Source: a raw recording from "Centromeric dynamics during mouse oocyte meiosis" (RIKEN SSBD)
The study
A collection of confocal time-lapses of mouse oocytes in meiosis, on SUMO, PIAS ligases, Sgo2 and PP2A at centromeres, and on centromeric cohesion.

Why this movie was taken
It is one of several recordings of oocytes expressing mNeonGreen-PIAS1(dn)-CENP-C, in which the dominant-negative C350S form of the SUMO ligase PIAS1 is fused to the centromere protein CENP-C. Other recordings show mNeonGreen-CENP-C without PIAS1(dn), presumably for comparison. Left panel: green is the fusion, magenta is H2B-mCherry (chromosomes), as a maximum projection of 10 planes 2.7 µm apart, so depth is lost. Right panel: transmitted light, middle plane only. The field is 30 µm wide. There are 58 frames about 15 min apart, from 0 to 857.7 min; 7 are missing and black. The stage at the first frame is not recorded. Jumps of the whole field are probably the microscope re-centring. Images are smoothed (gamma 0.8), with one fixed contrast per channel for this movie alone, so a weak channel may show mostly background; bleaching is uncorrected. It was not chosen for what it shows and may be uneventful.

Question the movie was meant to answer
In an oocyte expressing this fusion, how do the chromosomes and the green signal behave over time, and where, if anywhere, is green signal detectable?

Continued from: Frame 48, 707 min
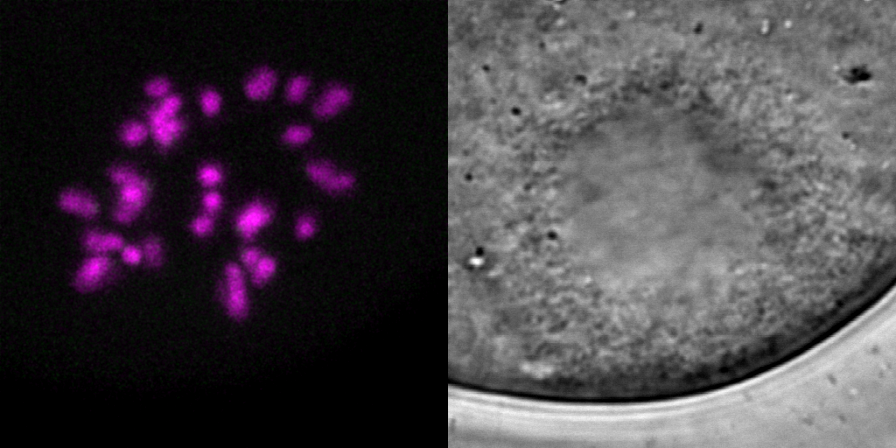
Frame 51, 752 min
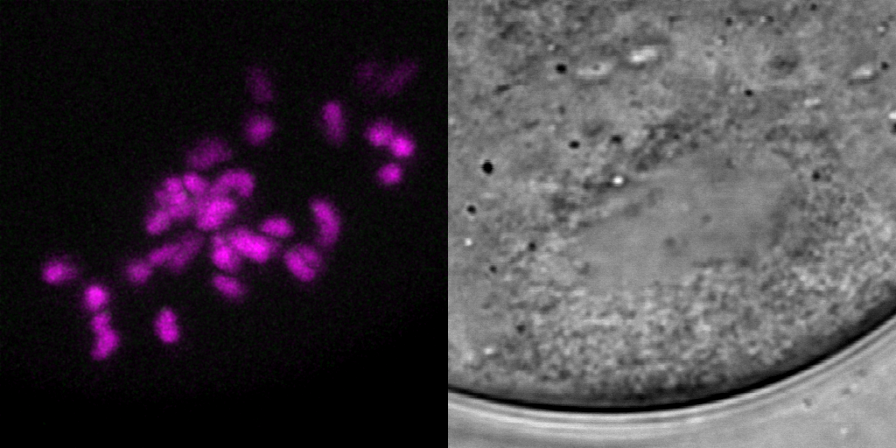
The meiosis II chromosomes have sorted into a crowded middle group and two outlying groups, a pattern that suggests partial congression on a spindle now seen more side-on. The organelle-poor zone changed from rounded to an oblique ellipse, about 16 by 7 µm. By 737 min a central cluster had formed with separate bodies beyond both ends, and by 752 min the whole set reached about 28 µm along the same axis. Turning of the spindle probably explains part of this change.

The central cluster, roughly 13 by 10 µm, is too thick and ragged for a metaphase plate. Outliers may be polar chromosomes that cannot biorient, or separated chromatids drawn polewards. A disordered anaphase II is possible, but most chromosomes remain central.

I count about 27–31 bodies, which again favours some separated chromatids over 20 intact dyads. Yet a curved body and one split along its length fit joined sisters, so cohesion loss looks partial at most. No centromeric mNeonGreen foci appear.

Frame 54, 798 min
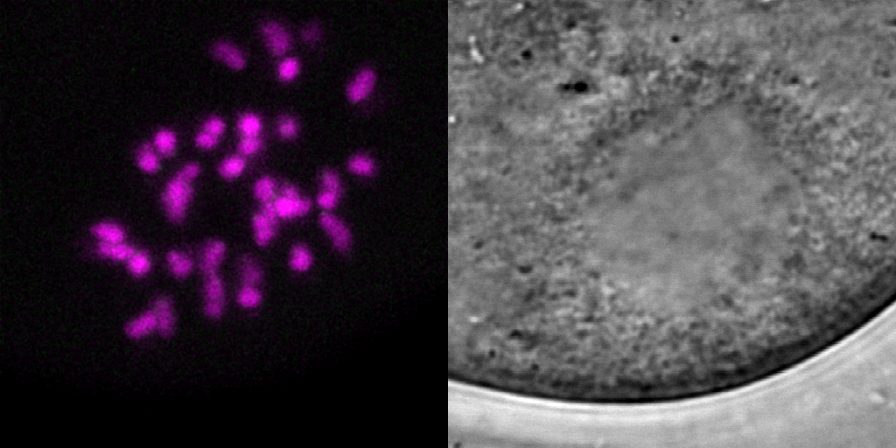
The meiosis II chromosomes lost the partial congression I described at 752 min, so this oocyte still cannot maintain a plate. The central group first tightened, and by 767 min it formed a rough column across the spindle axis with outliers beyond both ends. By 782 min it had opened into a loose ring, and by 798 min chromosomes lay scattered around small gaps. The organelle-poor zone rounded up over the same half hour, to about 14 by 13 µm. The spindle probably turned toward end-on, which would open a projected column into a ring, or it may have lost bipolar shape while unstable attachments released chromosomes.

The central chromosomes did not divide into two sets, which weakens disordered anaphase II.

I count about 28–32 bodies. Several form close pairs, and a clear V at 782 min fits joined sisters, so not every sister pair has come apart. Yet meiosis II chromosomes of a companion oocyte with CENP-C alone resolve into only about 20 larger bodies, so separation of some chromatids is a reasonable reading of the high count here, though pairs of dyad arms could still inflate it. No centromeric mNeonGreen foci appear.

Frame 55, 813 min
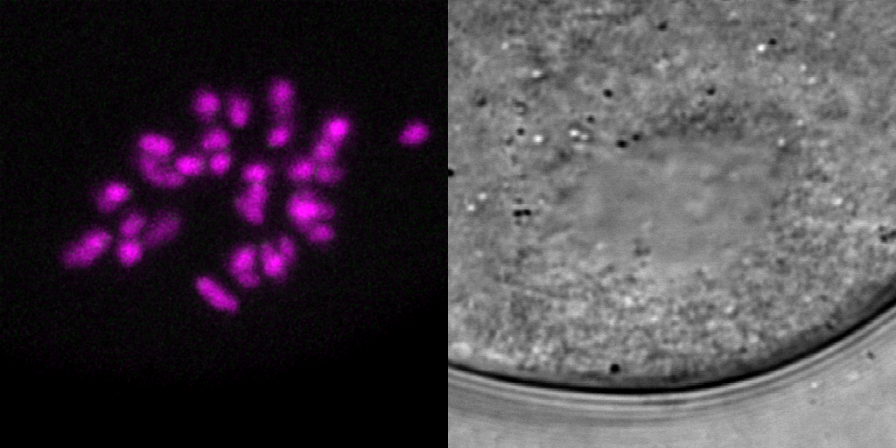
The meiosis II chromosomes are still in prometaphase II-like disorder, and the central column of 767 min has not re-formed. The organelle-poor zone, probably the spindle, changed from rounded to a flatter ellipse of about 15 by 9 µm. The main chromosome set narrowed along one axis, from about 21 to 16 µm, with bodies beyond both ends of the ellipse and one isolated about 5 µm past the rest. The spindle has probably turned more side-on, though a focus change could alter its outline.

If turning alone had opened the column into a ring, turning back should have restored it. Instead, most chromosomes line the zone's margins around gaps, so some have probably truly left the middle, perhaps through unstable attachments. The isolated body may be a polar chromosome or single chromatid.

I count about 27–29 bodies, several paired and one U-shaped, so sister cohesion remains unresolved. There is no anaphase II, and no centromeric mNeonGreen foci appear.

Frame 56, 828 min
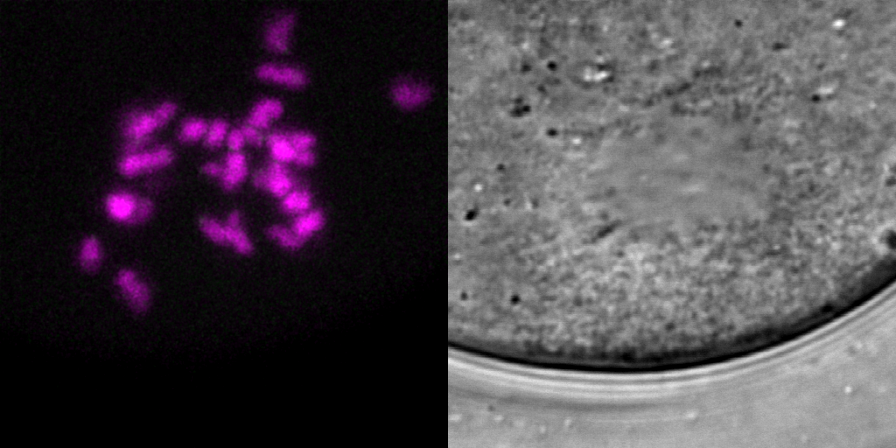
The meiosis II chromosomes have partly re-clustered but still form no plate, so disorder persists more than seven hours after anaphase I. The gaps at 813 min have partly closed, and about half the bodies now form a curved, knotted group roughly 10 by 10 µm, mostly within the organelle-poor zone. That zone has shrunk to about 12.5 by 8 µm, so the spindle may have shortened or tilted, and tilt could also create some of this crowding. Two bodies now lie in granular cytoplasm beyond the zone's flank, two lie beyond the opposite corner, and the isolated one remains about 6 µm from the rest. Persistent stragglers suggest failed capture or biorientation more than simple rotation.

I count about 22–25 bodies, fewer partly because of overlap. Several are rods about 4 µm long, and one V-shaped and one three-armed body fit joined sisters, though touching chromosomes could look alike; widespread cohesion loss remains unsupported. There is no anaphase II, and faint green at a few edges is near background, without centromeric mNeonGreen foci.

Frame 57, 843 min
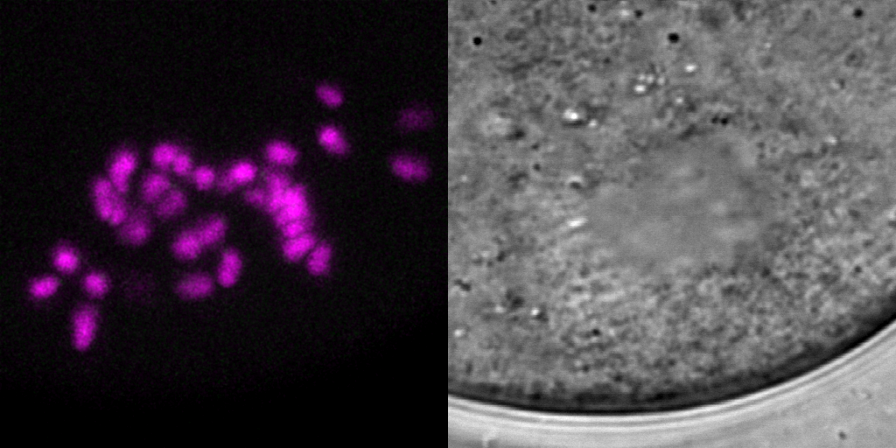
The meiosis II chromosomes have dispersed again, so the partial re-clustering at 828 min was temporary and this oocyte still cannot hold a plate. The knotted group has opened: about eight bodies now form a tight column some 7 µm long near one end of the organelle-poor zone, and most others spread toward its opposite end. Beyond each end lie about four outliers, up from two or three, stretching the whole set to about 28 µm. Because the zone stayed near 12.5 by 8.5 µm, spindle turning alone explains this less well; more chromosomes have probably been drawn poleward through unstable or one-sided attachments. The column sits off-centre, so it is not a convincing equatorial plate, and bodies between the ends argue against orderly anaphase II.

I count about 28–30 bodies, many short and isolated, and the earlier V and three-armed shapes are no longer distinct. This modestly favours some separated chromatids, but end-on dyads could look alike. No centromeric mNeonGreen foci appear.

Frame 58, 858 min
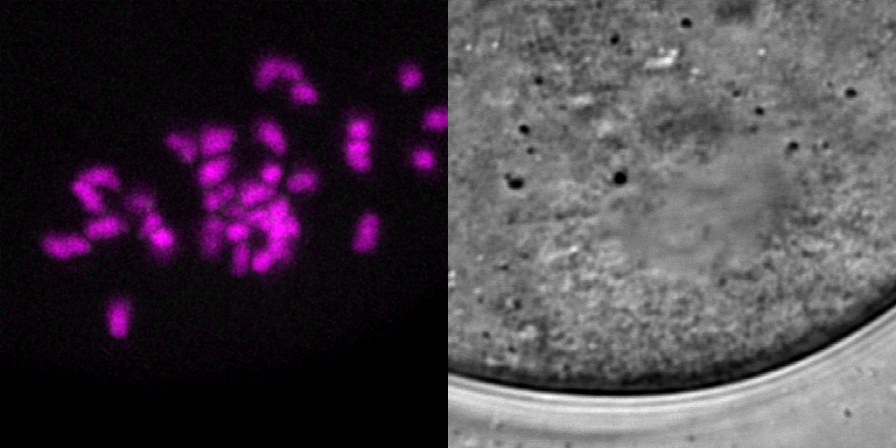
The meiosis II chromosomes have re-sorted into a middle cluster and two outlying groups, so the movie ends with partial congression but no plate, about 8.5 hours after anaphase I. The off-centre column at 843 min has given way to a broad group, roughly 7 by 10 µm, across the middle of the organelle-poor zone, while about seven bodies lie toward or beyond one end and a similar number beyond the other. This resembles 752 min, suggesting repeated gain and loss of alignment rather than anaphase II. Persistent outliers probably reflect unstable attachments or single chromatids, although rotation also reshapes the projection.

I count about 29–33 bodies; two curved or V-shaped ones may be joined sisters, so partial cohesion loss is plausible but unproven. Companion oocytes point the same way: two others that divided with this fusion also hold about 25–30 or more small meiosis II bodies, whereas one with CENP-C alone keeps about 20 in a compact set.

No centromeric mNeonGreen foci appear. Across the movie, the fusion coated whole chromosomes at breakdown, faded, returned around anaphase I and faded again, with only a weak pole-facing bias before anaphase. Since its centromeric pool is so dim in this oocyte, the disorder cannot be tied firmly to the fusion from this cell alone.

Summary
The oocyte left prophase arrest, with its germinal vesicle and nucleolus intact at 0 min and bivalents condensed by 30 min. Rising CDK1 probably drove this. The bivalents individualized and dispersed until about 105–135 min, bordered an open core by 181 min, tightened into a loose ring by 226 min and formed a ragged belt of parallel rods by 301 min, probably as microtubules captured and stretched them. Without a visible tight plate, homologues began separating by about 331 min, presumably through separase. By 361–406 min, two chromosome sets lay on either side of a boundary, with no bridge in view and a first polar body forming.

The retained chromosomes clumped briefly at 391 min, then scattered by 482 min. They repeatedly gained and lost partial alignment, with a middle group at 752 min, dispersal by 798 min and another middle group at 858 min. Spindle turning probably contributed, since depth is lost. No lasting metaphase II plate or anaphase II appeared.

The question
The movie answers this largely for the chromosomes and partly for the fusion. Chromosomes completed a first division by 391–406 min and stayed disordered in meiosis II from 482 to 858 min.

mNeonGreen was absent from chromatin at 0 min, when only a faint cytoplasmic haze was present, and coated whole chromosomes by 30–45 min. Relative to H2B-mCherry it fell to about a third by 135 min and a twelfth by 331 min, more than doubled again by 391 min as anaphase ended, and then faded close to background. Bleaching alone cannot explain a return, so the binding probably follows the cell cycle. From 241 to 331 min the remaining signal was 1.3–1.5 times stronger at pole-facing bivalent ends than along their sides, as a weak centromeric pool would be. Bright foci never appeared, although three companion oocytes with the same fusion have them, so this oocyte probably carries little fusion at its centromeres.

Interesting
1. The chromosome coat appeared at envelope breakdown, faded, and returned around anaphase I. CENP-C-bearing fusion may bind chromatin generally when CDK1 activity is low. A companion oocyte with CENP-C alone behaves the same way, so I am fairly confident that the coat does not need PIAS1(dn), but not of the CDK1 link. CDK inhibition or cyclin B1 that cannot be destroyed, with the coat measured, would test it.

2. Anaphase I began about five hours after breakdown without a tight plate. A companion with CENP-C alone took about six hours or more from a similarly ragged belt, so the evidence for weak checkpoint control is slight. More control oocytes, Mad2 staining and securin or cyclin B1 imaging would settle it.

3. Meiosis II chromosomes kept losing alignment, and they often resolved into more bodies (up to about 33) than 20 dyads. Two other oocytes that divided with this fusion also hold many small bodies, while one with CENP-C alone keeps about 20 larger ones. Partial loss of centromeric cohesion is therefore likely enough to test, though a few V-shaped pairs show that it is incomplete, and the weak centromeric signal here leaves the cause open. Chromosome spreads stained for centromeres, Rec8 and Sgo2, plus cold-stable microtubule assays, would separate cohesion loss from unstable attachments.

